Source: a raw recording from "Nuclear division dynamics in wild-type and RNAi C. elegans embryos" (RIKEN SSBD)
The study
A collection of 3D time-lapse DIC recordings of early C. elegans embryos, either wild type or with one gene silenced by RNAi, made to measure the dynamics of nuclear division.

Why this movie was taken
It is one of the wild-type (N2) recordings in the collection, with no gene silenced. It was not chosen for what it shows and may be uneventful. Imaging is label-free DIC, so there are no fluorescent markers and the grey relief reflects optical differences, not a specific molecule. The six panels are six focal planes of the same embryo, 3.5 µm apart, in reading order (top row, then bottom row); they are not six embryos, and a nucleus can pass from one panel to the next. Only these planes are shown, with no projection. Scale 0.158 µm per pixel. There are 180 frames, 40 s apart, from 0 to 119.3 min of recording; time since fertilisation is not recorded. Anterior is not marked. Each frame was shrunk and divided by its median brightness, so overall brightness changes are not meaningful. 25 frames are missing and appear black; these are gaps in this copy, not events.

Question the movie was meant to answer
When and where do nuclei divide in an untreated early embryo, and how do their number, position and timing change during the recording?

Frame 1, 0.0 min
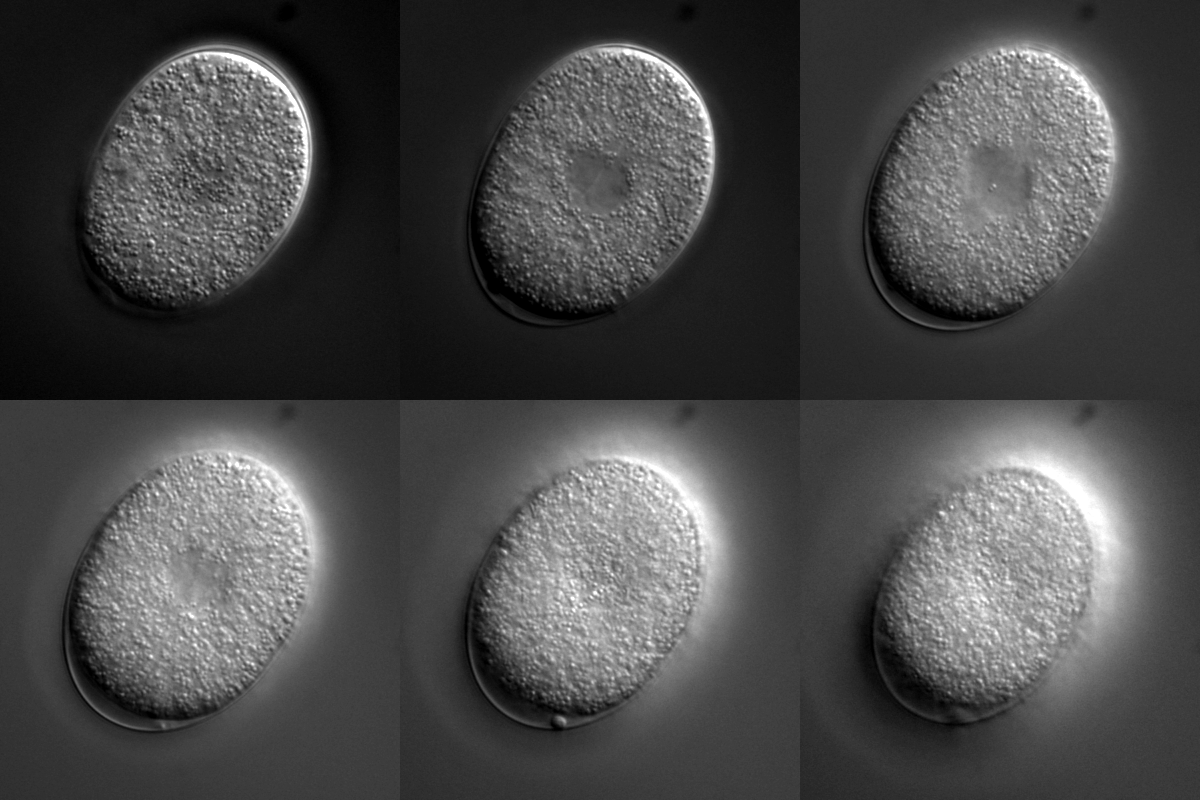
This is a one-cell C. elegans embryo, a zygote enclosed in a rigid eggshell and packed with yolk granules and other organelles. Those granules scatter light in DIC, while nuclei and spindles exclude them and appear as smooth areas. In this species, sperm and egg pronuclei meet, move to the cell centre with the sperm-derived centrosomes, and enter mitosis together. PAR polarity and cortical dynein then pull the spindle toward the posterior, so the first cleavage yields a larger AB and a smaller P1, whose descendants divide on different clocks. This untreated recording follows when and where those nuclei divide, providing a baseline for the RNAi embryos.

The zygote has not yet cleaved: no furrow or cell boundary crosses it in any plane. A single granule-free area lies near its centre, clearest in the second and third planes, so the pronuclei have probably already met and centred. A faint line inside it could be the boundary between them or early chromosome alignment; the ragged outline, without a crisp envelope, suggests the cell is near or just past pronuclear envelope breakdown. A small body in the gap under the eggshell at one pole is probably a polar body, which usually marks the anterior, but polarity must await the division.

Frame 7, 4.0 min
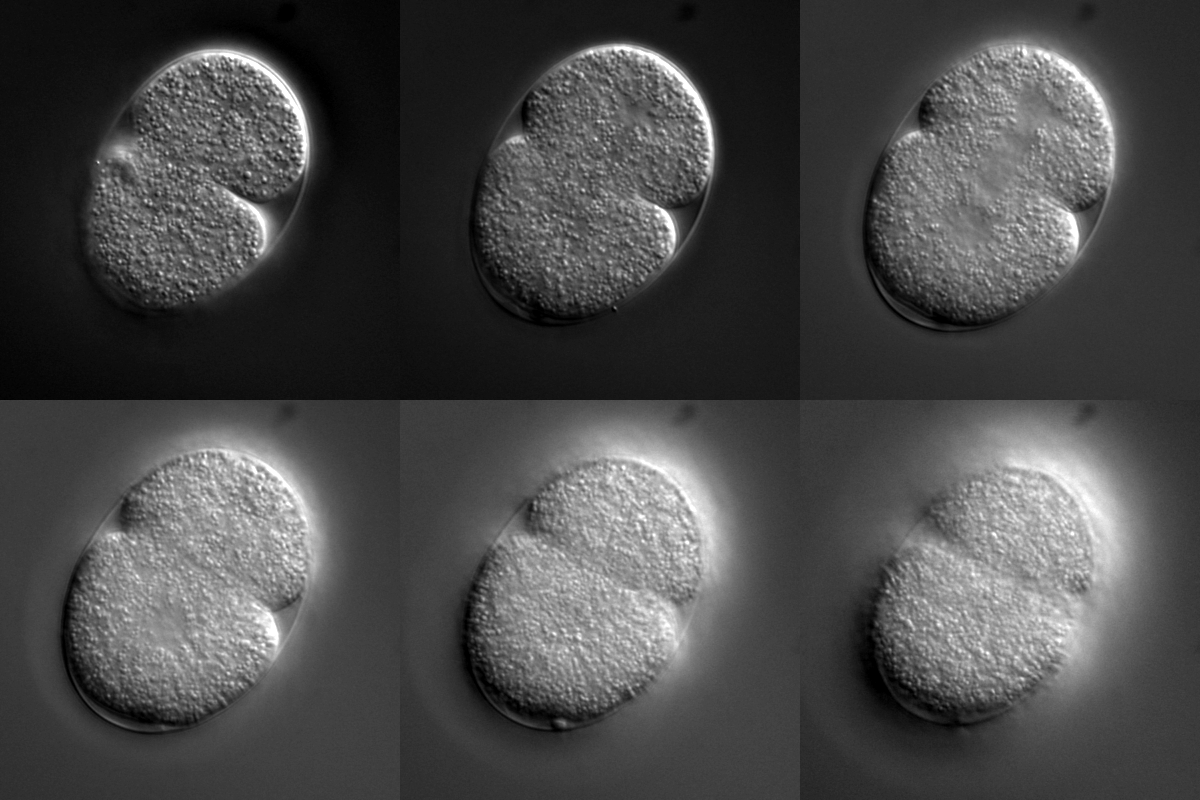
The zygote has gone through mitosis and is now well into its first cleavage. By 1.3 min the central granule-free area had shrunk and lost definition, supporting the earlier reading that the pronuclear envelopes were breaking down. By 2.7 min a smooth, elongated spindle region lay along the long axis, reaching toward the pole opposite the polar body, and the cortex was just starting to indent. In the next 1.3 min the furrow cut in deeply from both sides, probably as RhoA-driven actomyosin tightened around the equator where spindle signals converge.

The furrow is off-centre, leaving a larger future cell on the polar-body side. This fits AB at the anterior and P1 at the opposite end, the expected result of stronger posterior cortical pulling. Cytokinesis looks unfinished: a boundary crosses the deeper planes, but cytoplasm still joins the halves in the upper ones. Smooth areas in each half are probably the separated spindle poles and chromosome sets; no crisp daughter nuclei have appeared.

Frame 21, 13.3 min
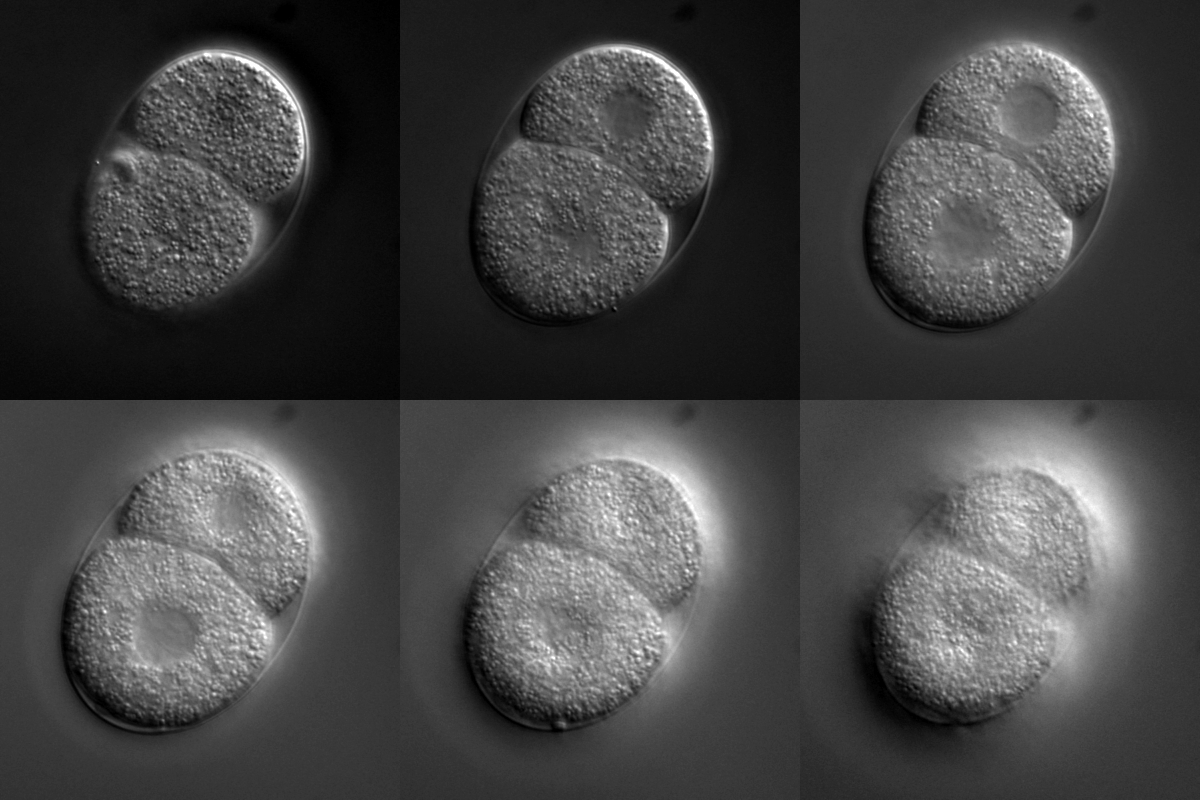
The embryo completed its first cleavage and is now an AB–P1 pair, with AB apparently starting the next mitosis first. By 5.3 min a continuous boundary separated the cells, and small clear areas lay on either side of it where the daughter nuclei were re-forming. A flattened, slit-like smooth zone crossed P1 beyond its nucleus, probably the posterior centrosome, which is known to spread into a disc as cortical pulling continues through telophase.

By 7.3 min both nuclei were round and growing as nuclear import resumed. AB's nucleus then moved from near the boundary to its cell centre by 10.0 min, probably drawn by its centrosomes and microtubules.

At 13.3 min P1's nucleus is still crisp and round, whereas AB's has a ragged edge and smooth cytoplasm around it in neighbouring planes, suggesting enlarging asters in late prophase. AB also bulges into P1, consistent with mitotic rounding. AB's lead supports the polarity inferred earlier; in wild type it reflects faster accumulation of mitotic activators such as PLK-1 and later checkpoint delay in P1.

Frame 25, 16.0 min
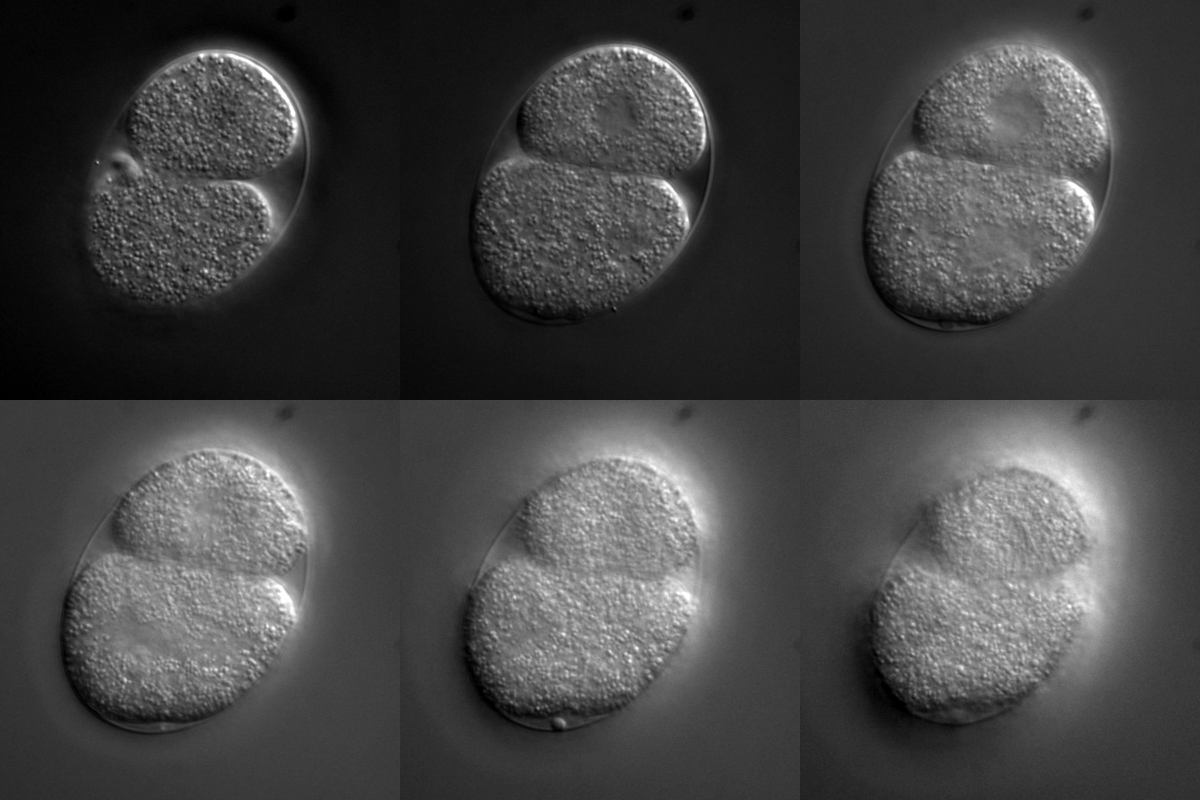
AB has gone through nuclear envelope breakdown and built a spindle that now appears to be in anaphase, while P1 follows about two minutes behind. AB's ragged nuclear area lost its outline by about 14.7 min, and by 15.3 min a smooth, elongated spindle region crossed the cell. At 16.0 min, clear areas lie toward opposite sides of AB in neighbouring planes, so the spindle is transverse to the embryo's long axis and tilted in depth. No furrow is visible yet.

Between 15.3 and 16.0 min, AB quickly lengthened sideways and the AB–P1 boundary swung oblique to the long axis. One end of AB advanced along the eggshell as P1's edge there drew back. Probably the elongating spindle and confining shell skew AB; in wild type, its more posterior daughter becomes ABp and marks dorsal.

P1's nucleus was crisp at 15.3 min but is now smaller and ragged, suggesting mitotic entry. This supports the AB-first timing.

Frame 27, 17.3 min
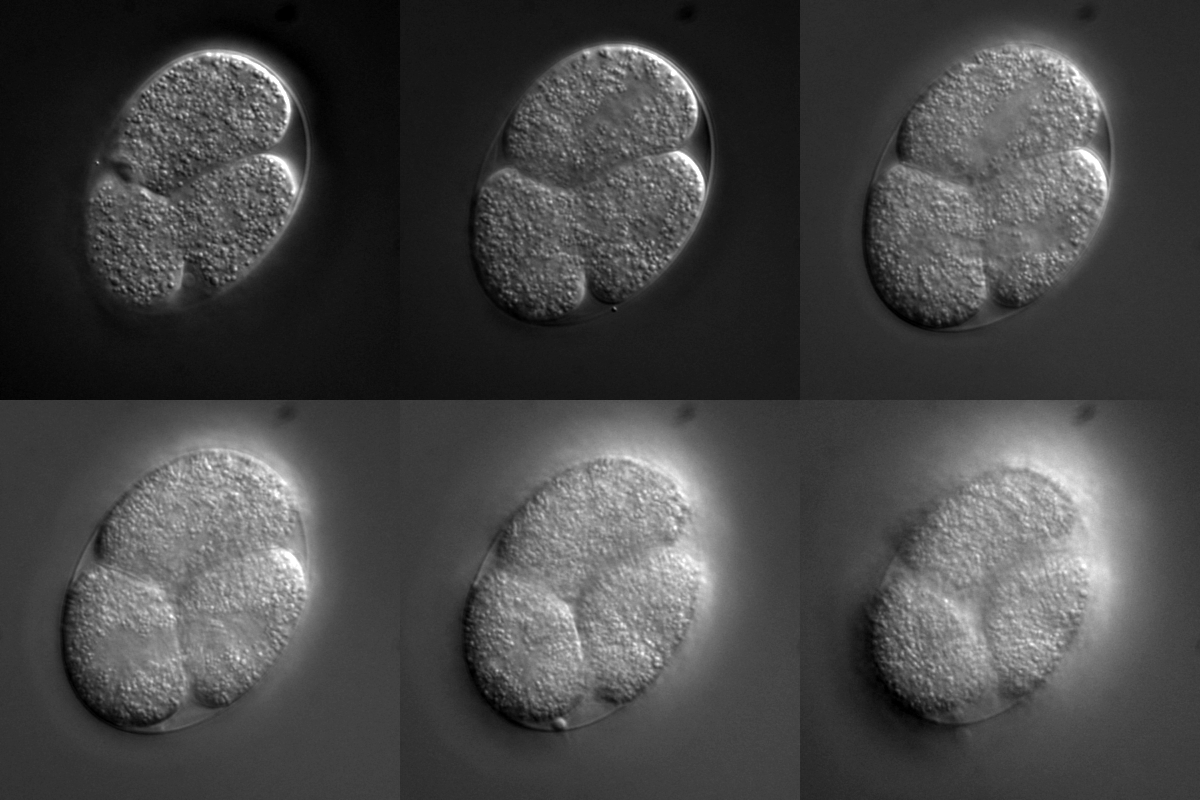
AB is now in cytokinesis, splitting into ABa and ABp. At 16.7 min its furrow was only a notch at the anterior surface in the shallow planes but already divided the cell in the deepest ones. By 17.3 min it cuts deeply from the anterior side, with cytoplasm still joining the halves near P1 in the shallow planes. The contractile ring is therefore closing unevenly, probably because eggshell and P1 contact make cortical tension unequal around it. The furrow confirms the transverse AB spindle. Smooth zones persist in both halves, but no crisp nuclei have re-formed.

The AB half that was advancing along the shell has slid further posteriorly, making it the likely ABp, while P1 bulges into the cleft between the halves. This skew begins the rhomboid four-cell arrangement.

P1's nuclear outline has gone, and an oblong smooth region now lies roughly along the embryo's long axis. This is probably its spindle, aligned for another anterior–posterior division; P1 has not furrowed.

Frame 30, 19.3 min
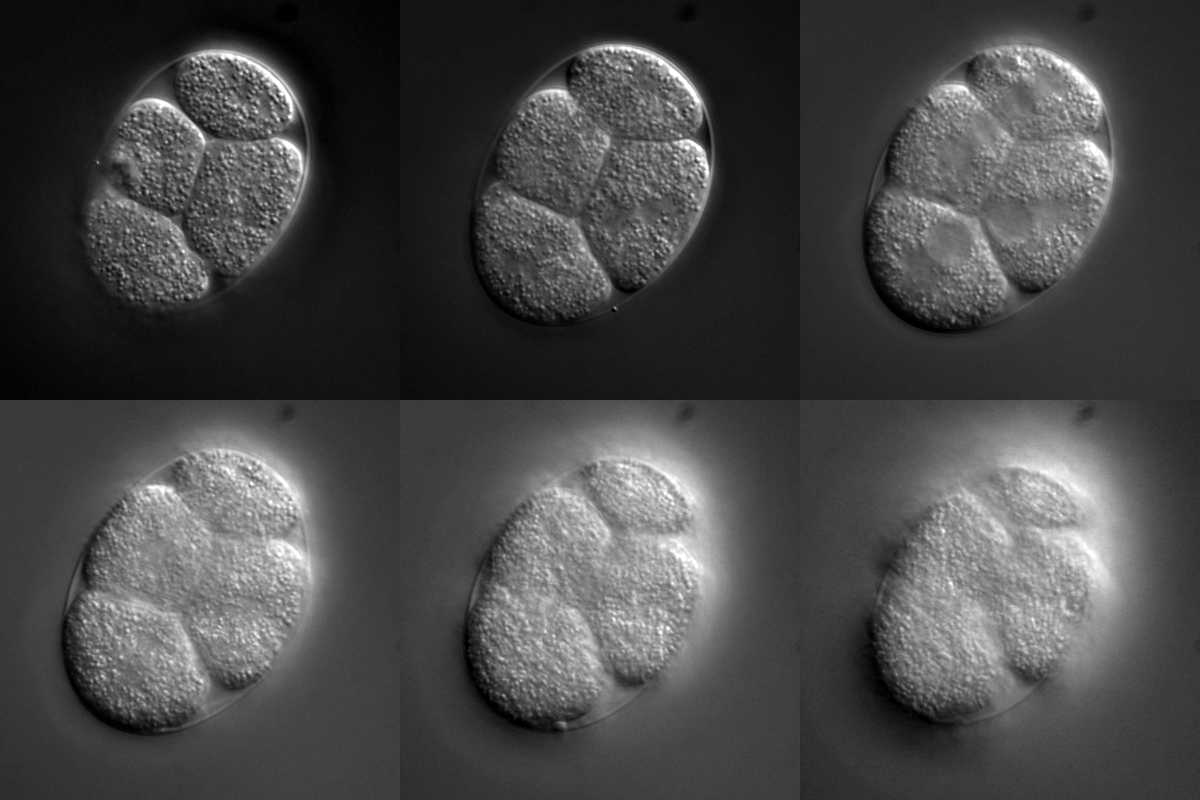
The embryo has reached the four-cell stage, with P1 dividing into a larger EMS and a smaller posterior P2. P1's spindle region stretched along the long axis toward the posterior by 18.0 min, confirming its suspected orientation. At 18.7 min the furrow was shallow in the upper planes but already separated P2 in the deepest; by 19.3 min a boundary crosses the shallow planes, so cytokinesis is complete or nearly so. The off-centre cut suggests posterior PAR polarity was re-established in P1. Its furrow trails AB's by about two minutes, preserving the earlier lag.

ABa and ABp have finished separating, and their nuclei are re-forming as crisp, round areas beside the shared boundary; EMS and P2 show only diffuse clear zones. The AB cleft has closed as the daughters flattened together, probably as mitotic cortical tension relaxed and adhesion spread. ABp now meets EMS centrally and P2 posteriorly. This rhomboid marks ABp as dorsal, EMS as ventral; in other work, P2 contact instructs ABp through Notch and EMS through Wnt.

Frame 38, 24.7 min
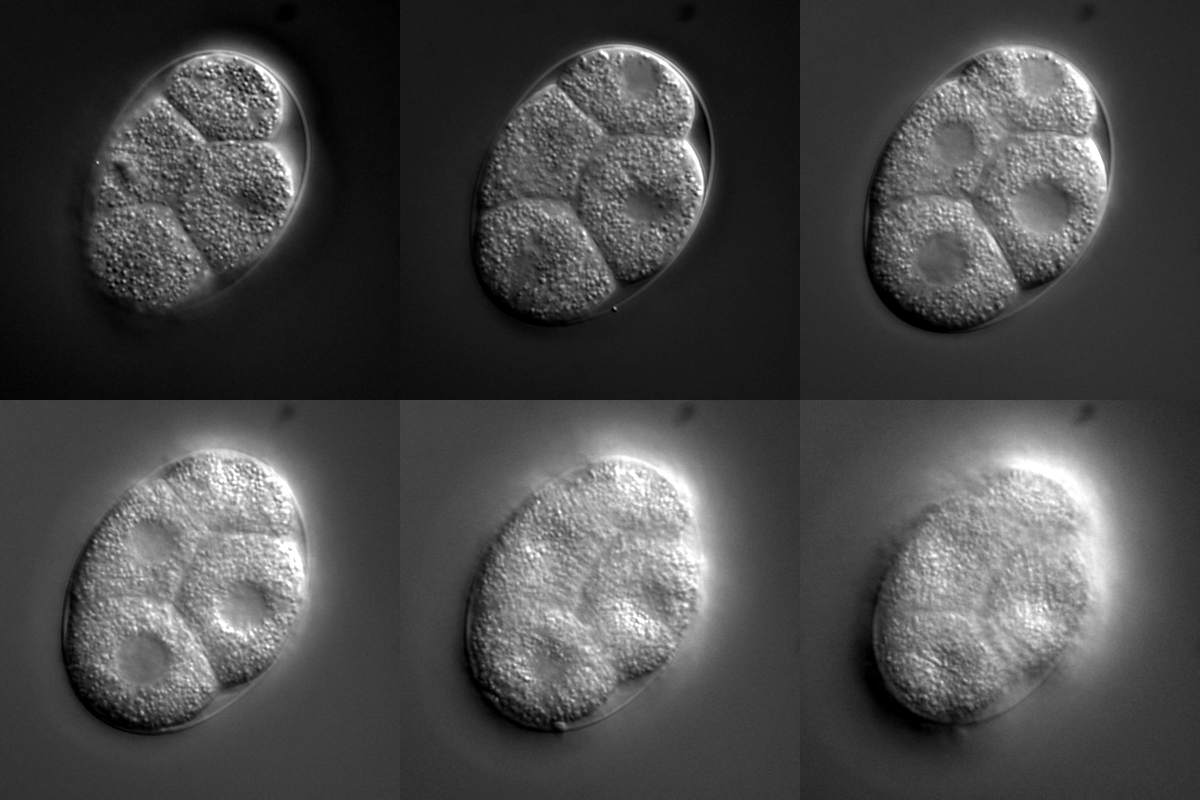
The four-cell embryo has passed through interphase without dividing again, and the AB daughters are approaching the next mitosis ahead of EMS and P2. ABa and ABp kept their lead: their nuclei were already crisp and swelling while those of EMS and P2 re-formed near their shared boundary, becoming distinct by about 21.3 min. All four nuclei then moved away from their birth boundaries, probably drawn by centrosome-anchored microtubules as nuclear import enlarged them. P2's nucleus now sits toward its outer side.

By 24.0 min, ABa and ABp hold the largest nuclei and bulge more convexly against EMS, consistent with early mitotic rounding. ABp's nuclear area looks slightly drawn out, perhaps because asters are clearing granules beside it. Both nuclei remain visible, so prophase is likely but envelope breakdown is not evident.

EMS and P2 have flattened together, closing the cleft left by cytokinesis, as the AB sisters did earlier. The rhomboid arrangement holds, keeping P2 touching both ABp and EMS.

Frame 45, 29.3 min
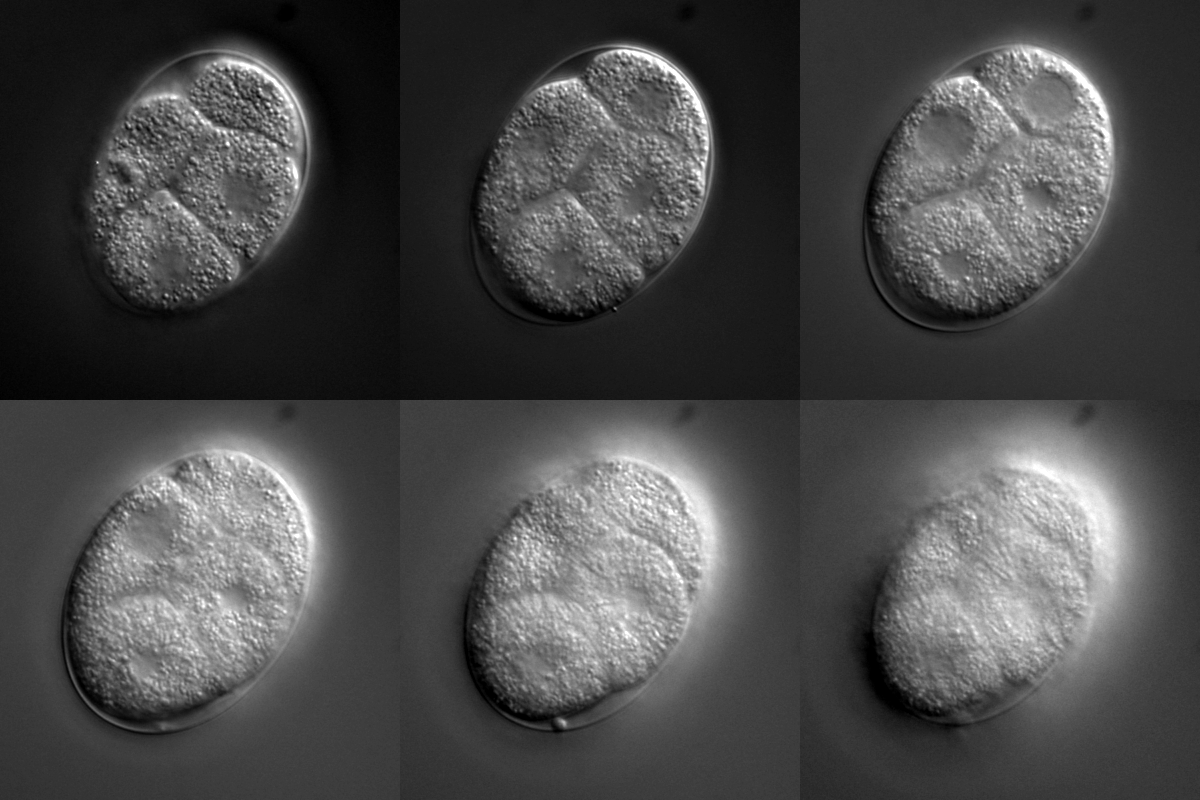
ABa and ABp have entered mitosis together, while EMS and P2 still keep distinct nuclei. The AB nuclei were large and round at 25.3 min, but by 28.0 min each had become a smaller, ragged clear area, so their envelopes probably broke down between those times. This supports the earlier prophase reading and preserves AB's lead.

By 29.3 min, both AB cells show small central clear patches in the middle planes and diffuse clear zones in shallower and deeper ones. Their spindles are therefore probably viewed nearly end-on, along the left–right axis as expected in wild type. They may be in metaphase or early anaphase; no furrow is evident.

EMS and P2 nuclei have grown, and EMS's looks softer-edged, perhaps as prophase begins. The cells have also shifted: ABa drew back from the anterior shell, P2 filled the gap beside ABp, and a notch opened between EMS and P2. Mitotic cortical tension probably drove this rearrangement within the shell.

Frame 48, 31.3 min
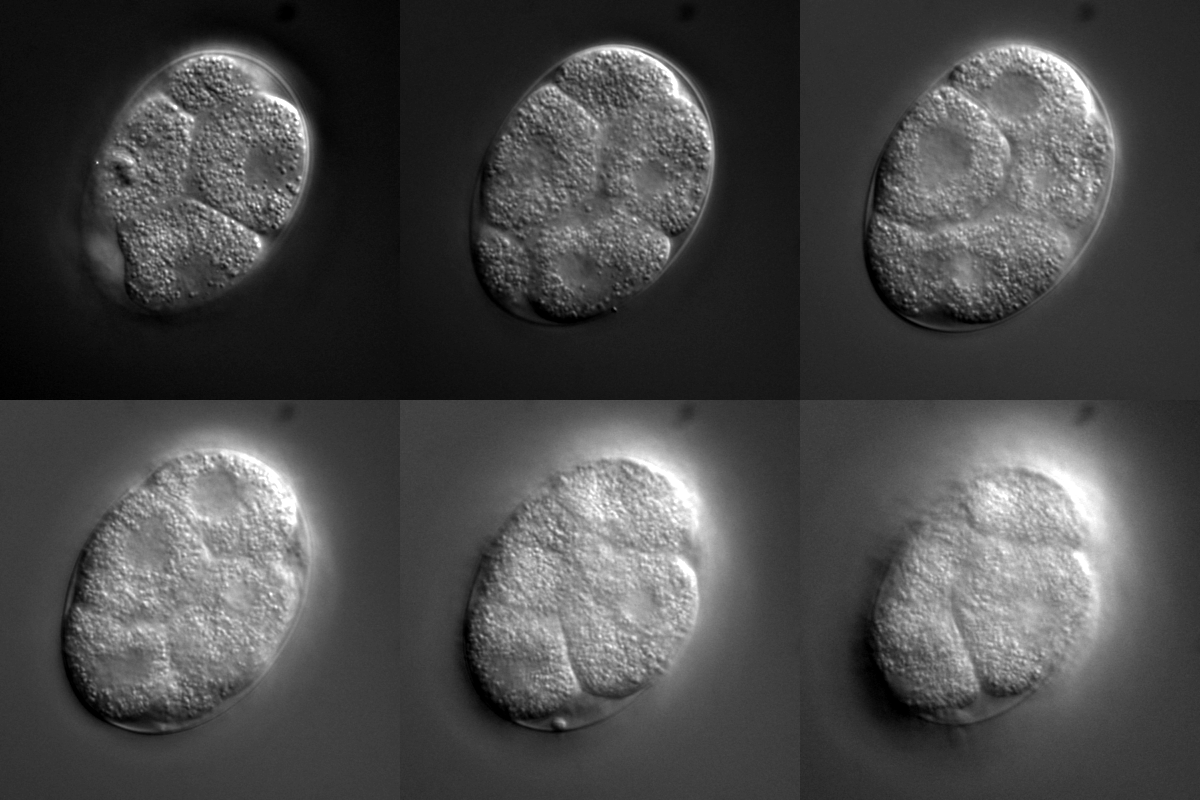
ABa and ABp have carried their chromosomes apart through the depth of the embryo and are apparently in cytokinesis. Each now has separate clear areas in shallow and deep planes, supporting the earlier end-on spindle reading. Their furrows lie nearly parallel to the image planes, so completion is hard to judge.

The sister pairs also skewed rapidly. From 30.0 to 31.3 min, the deeper halves moved anteriorly relative to the shallower ones, and a deep cleft opened between the ABa and ABp progeny. In wild type, chiral actomyosin flow helps tilt these divisions, placing left daughters ahead of right. If the stack is unmirrored and runs away from the viewer, the deeper, leading cells are ABal and ABpl.

Between EMS and shallow ABa, a granule-poor lobe filled with granules by 31.3 min, probably cortex bulging ahead of inflowing cytoplasm, perhaps from ABal.

EMS has rounded around a large, still-visible nucleus, suggesting prophase; P2 also keeps its nucleus, preserving AB's lead.

